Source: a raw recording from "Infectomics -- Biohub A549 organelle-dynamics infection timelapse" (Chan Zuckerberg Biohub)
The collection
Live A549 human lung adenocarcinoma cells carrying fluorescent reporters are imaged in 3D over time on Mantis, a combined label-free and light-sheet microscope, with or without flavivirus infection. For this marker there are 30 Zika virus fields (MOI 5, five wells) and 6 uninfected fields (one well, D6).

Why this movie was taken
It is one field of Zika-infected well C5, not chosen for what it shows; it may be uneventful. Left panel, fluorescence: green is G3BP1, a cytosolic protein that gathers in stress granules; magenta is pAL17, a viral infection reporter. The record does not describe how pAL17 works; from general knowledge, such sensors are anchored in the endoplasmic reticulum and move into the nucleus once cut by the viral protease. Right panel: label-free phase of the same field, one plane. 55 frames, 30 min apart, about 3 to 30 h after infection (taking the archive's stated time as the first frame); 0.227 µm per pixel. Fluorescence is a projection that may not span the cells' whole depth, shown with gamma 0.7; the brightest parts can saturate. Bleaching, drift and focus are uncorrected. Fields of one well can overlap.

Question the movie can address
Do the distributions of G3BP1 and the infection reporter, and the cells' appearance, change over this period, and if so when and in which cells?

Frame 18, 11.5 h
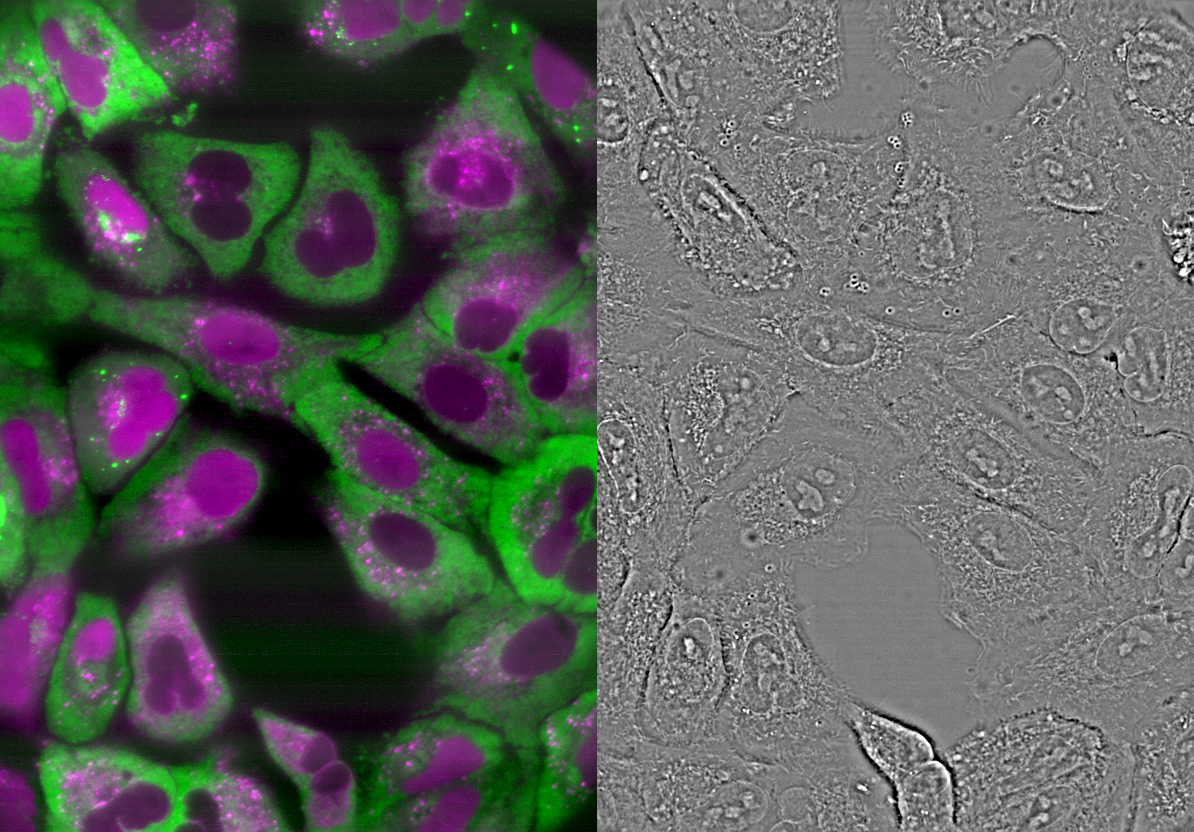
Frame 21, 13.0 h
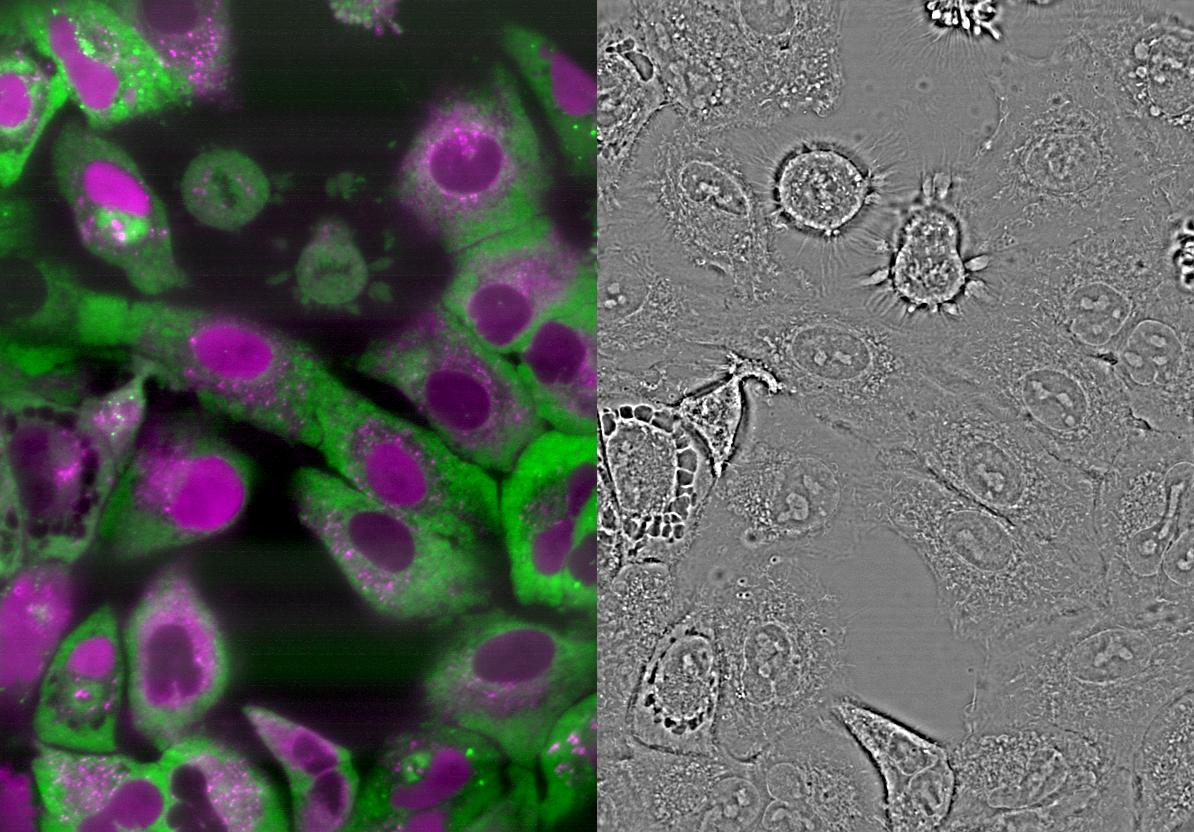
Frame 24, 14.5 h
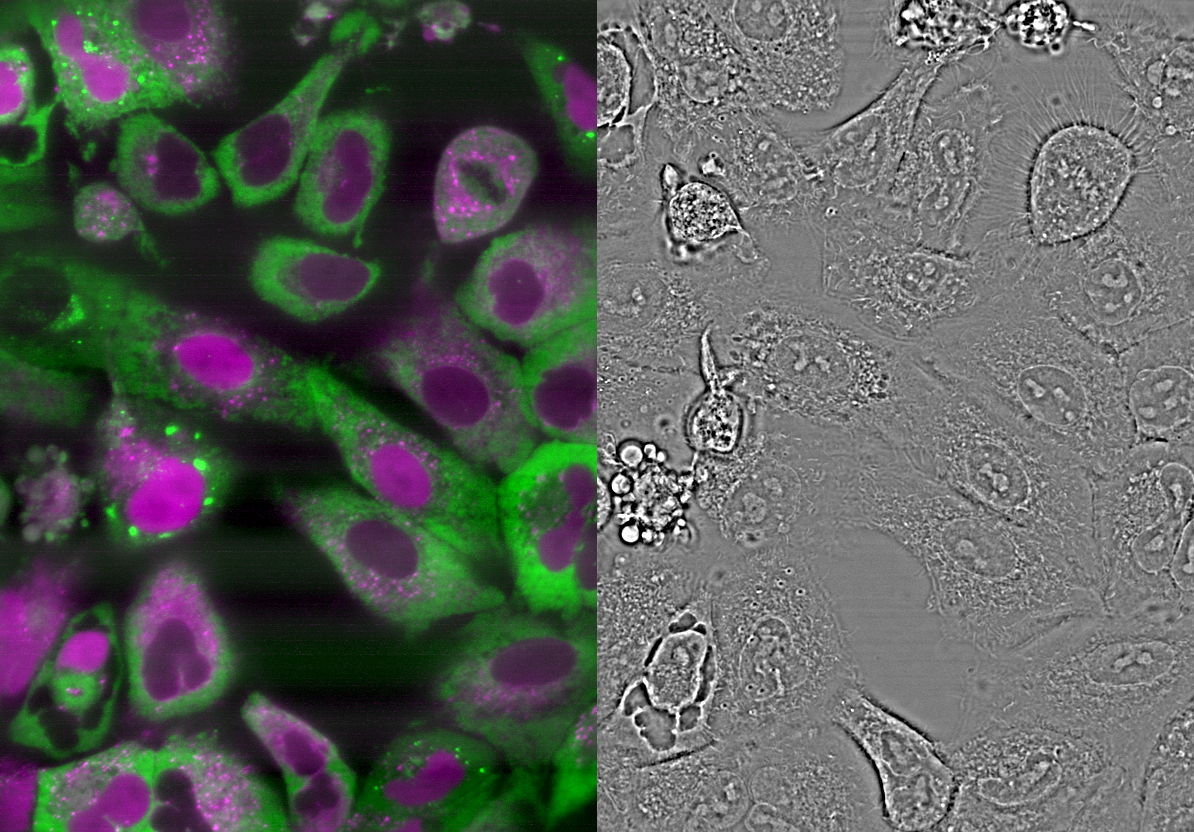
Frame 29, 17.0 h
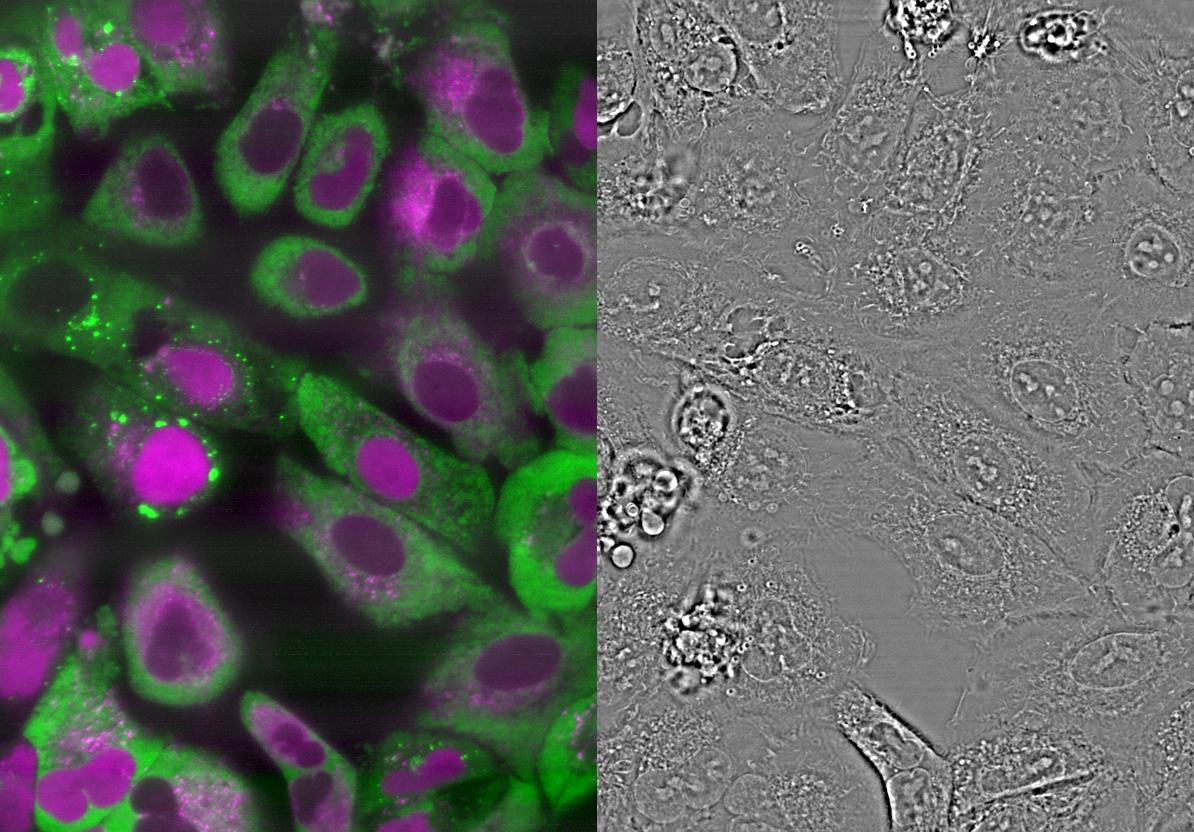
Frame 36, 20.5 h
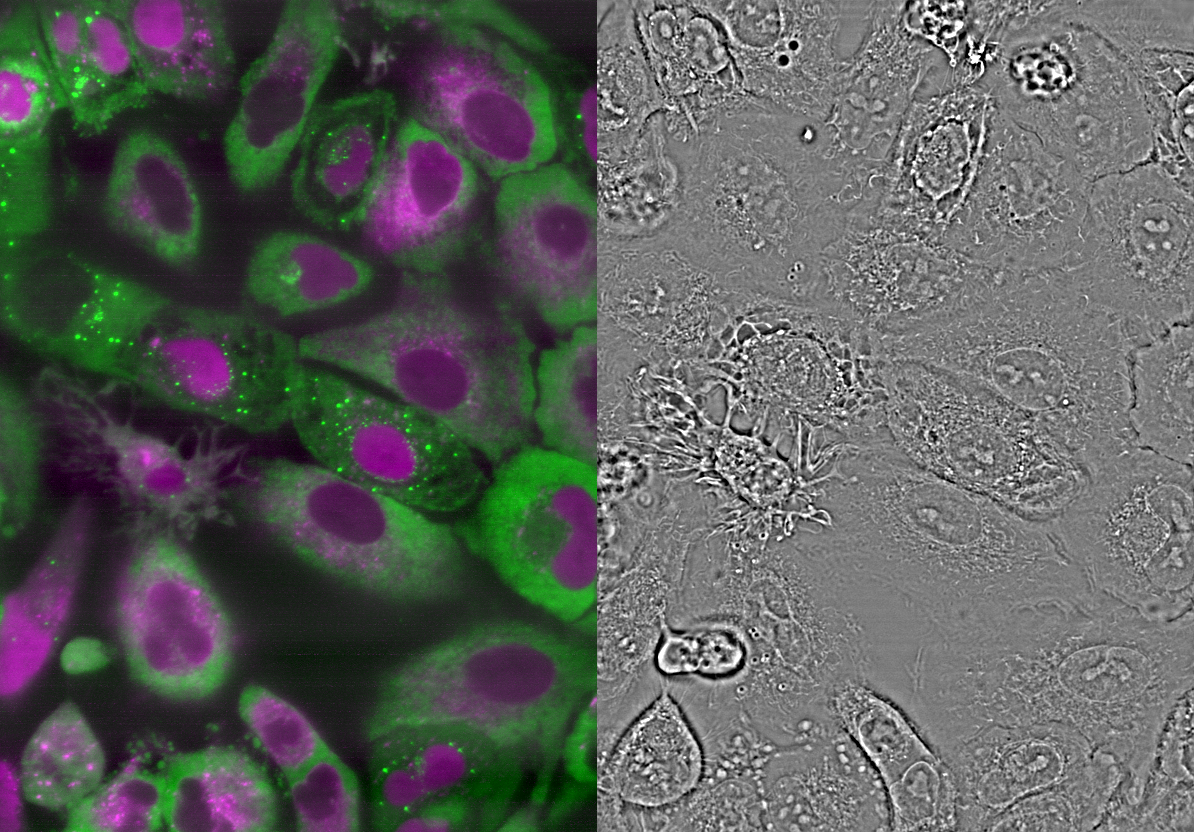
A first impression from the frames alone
G3BP1 foci often dwindle before a cell dies, so dissolution may mark commitment to death rather than recovery. Seen: the left-edge cell disperses foci by 11.0 h, vacuolates at 12.5 h and blebs by 13.5 h. The small cell above centre goes from several foci at 19-19.5 h to one patch at 20.5 h and blebs at 21.0 h. The lobed-nucleus cell's foci are visibly weaker at 29.0 h than at 28.5 h, just before contraction. The lower-left cell loses most foci at 29.5 h and blebs at 30.0 h. The notes treat these one by one. Inference: caspase action, energy failure or loss of RNA scaffolds could dissolve condensates before visible death. It is not universal: the two elongated cells still held foci at 20.5 h before collapsing by 21.5 h, and the pair's right member kept large bodies to 19.0 h.

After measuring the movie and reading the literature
Stress-granule loss does not reliably precede death
In a Zika-infected lung-cell culture, spots of the protein G3BP1 faded to 30% or less of their peak before death in only 6 of 20 dying cells that I traced, while 3 of 6 cells that lived to the end also lost theirs, so fading is not by itself a sign that a cell is about to die.

Two needed tests are missing. I did not compute the risk of death for cells keeping foci against those losing them, and no caspase or finer-time data exist. Cells were chosen and centred by eye. What follows holds for 26 foci-bearing cells in four infected wells.

G3BP1 spots appear in many cells of the infected fields and are nearly absent from the uninfected field viewed. The first reader noticed that spots often dwindle before death and proposed that dissolution marks commitment to it.

The sightings are partly right. The left-edge cell falls from 20 spots to none, then vacuolates and blebs. The small cell falls from eight to one while G3BP1 gathers beside its nucleus. The lobed cell still has ten of 22 spots in its last flat frame; the lower-left cell has too few to judge.

The general claim is not supported. Of 20 dying cells, 6 were at or below 30% of their peak in the last frame before blebbing and 10 were at or above 50%; other thresholds gave 5-7 and 8-10. Some of the low counts are spots merging into a patch. Sustained loss occurred in 10 of 20 dying cells and in 3 of 6 cells alive at the end. A B5 cell cleared about 40 spots and was intact 5.5 h later; a D5 cell went from 32 to one in 30 min and lived 12.5 h more; a C6 cell lost and re-formed its spots and lived. Another D5 cell lost its spots, regained 34 and had 28 just before blebbing.

Some counts favour the first reader. The median dying cell was at 47% of peak, and 6 of 13 sustained losses were followed by death within 2 h, five without any return of spots. A modest rise in risk after loss is therefore possible. The D5 survivor may also have been at an earlier stage of infection.

The best reading is that spots form, gather, disperse and sometimes return, with no fixed relation to death. The cause is untested, and so is whether the juxtanuclear patches are viral replication sites, where G3BP1 has been reported (PMC6613768). Sporadic oscillation of stress granules in flavivirus-infected cells is in print, as cited in PMC5225315, so only the case is new.

The projection may miss part of a cell and could fake a single loss; sharp spots in neighbours make it an unlikely general cause. Half-hour sampling cannot show what happens in the last minutes.

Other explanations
1. Dissolution marks commitment to death: about 5% as a general rule; about 15% as one route in a subset. For: 6 of 13 losses were followed by death within 2 h. Against: 10/20 dying cells kept at least half their peak, and 8 of 13 losses led to survival or at least partial re-formation.
2. Recovery from stress: for, 3 of 6 survivors lost foci and two of these did not visibly re-form them. Against: foci re-formed in 6 of 13 losses and five cells died without return. Likely in some cells.
3. Redistribution into a juxtanuclear patch: seen in main C and G, B5 D4a, C6 D2a, D2b and the C6 and B5 survivors; no clear patch in the left-edge cell, the D5 survivor or D5b. A real contributor to about half of the losses.
4. Projection, focus or rounding: the projection may miss part of the cell, so a single loss could be movement out of depth, and contracted or blebbed cells cannot be counted reliably. Sharp foci in neighbouring cells in the same frames, and flat shape during loss, argue against this as the general cause. Contrast-relative scoring largely removes uniform bleaching.
5. Caspase action, energy failure or RNA loss: not testable here.

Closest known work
Nearest opened: PMC5225315 (passages), which states that earlier work found few, sporadically oscillating stress granules in dengue-infected Huh7 cells, citing Ruggieri 2012 (PMC3873964, seen only as a citation: 'Dynamic oscillation of translation and stress granule formation mark the cellular response to virus infection'). Same kind of cycling; virus and cell line differ. It reports finding no stress granules in its own dengue-infected Huh7 cells.

PMC6613768 (passages opened): fixed Zika-infected cells, about 10% with foci at 24 h; G3BP1 co-localises with replication sites. Not time-lapse, no link to death in the passages read.

PMC13497286 (passages opened): live G3BP1 imaging in MHV and SFV infection; granules dissolve as infection proceeds. No alignment to single-cell death in the passages read.

PMC9562925 (abstract only): persistent granules lead to death and clearance to survival in stressed cells, opposite to the claim.
PMC8857493 (abstract only): flaviviruses recruit VCP-NPL4 to disassemble stress granules.

Left as new: only the case, that is loss and re-formation of G3BP1 foci in single Zika-infected A549 cells set against death.

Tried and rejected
Tests not run: a matched hazard of death for cells keeping versus losing foci; blind or automatic cell selection; tracking in B6; any caspase or finer-time test (not possible with these data).
A first spot detector gave no output and was replaced.
The main bright cell's circle was misplaced in a check and corrected in a check. The D5 triangular cell's death was moved from frame 45 to 44 after viewing tiles.
A bright-area measure was contaminated by neighbours and not used.
Dips of one to three frames in main B, main J and B5 D4b were not counted as sustained losses; at the looser threshold B5 D4b counts as a sixth loss leading directly to death, and at the strict one main J counts as direct while B5 D4a and C6 D2b drop out.
Reporter nuclear ratios are crude.

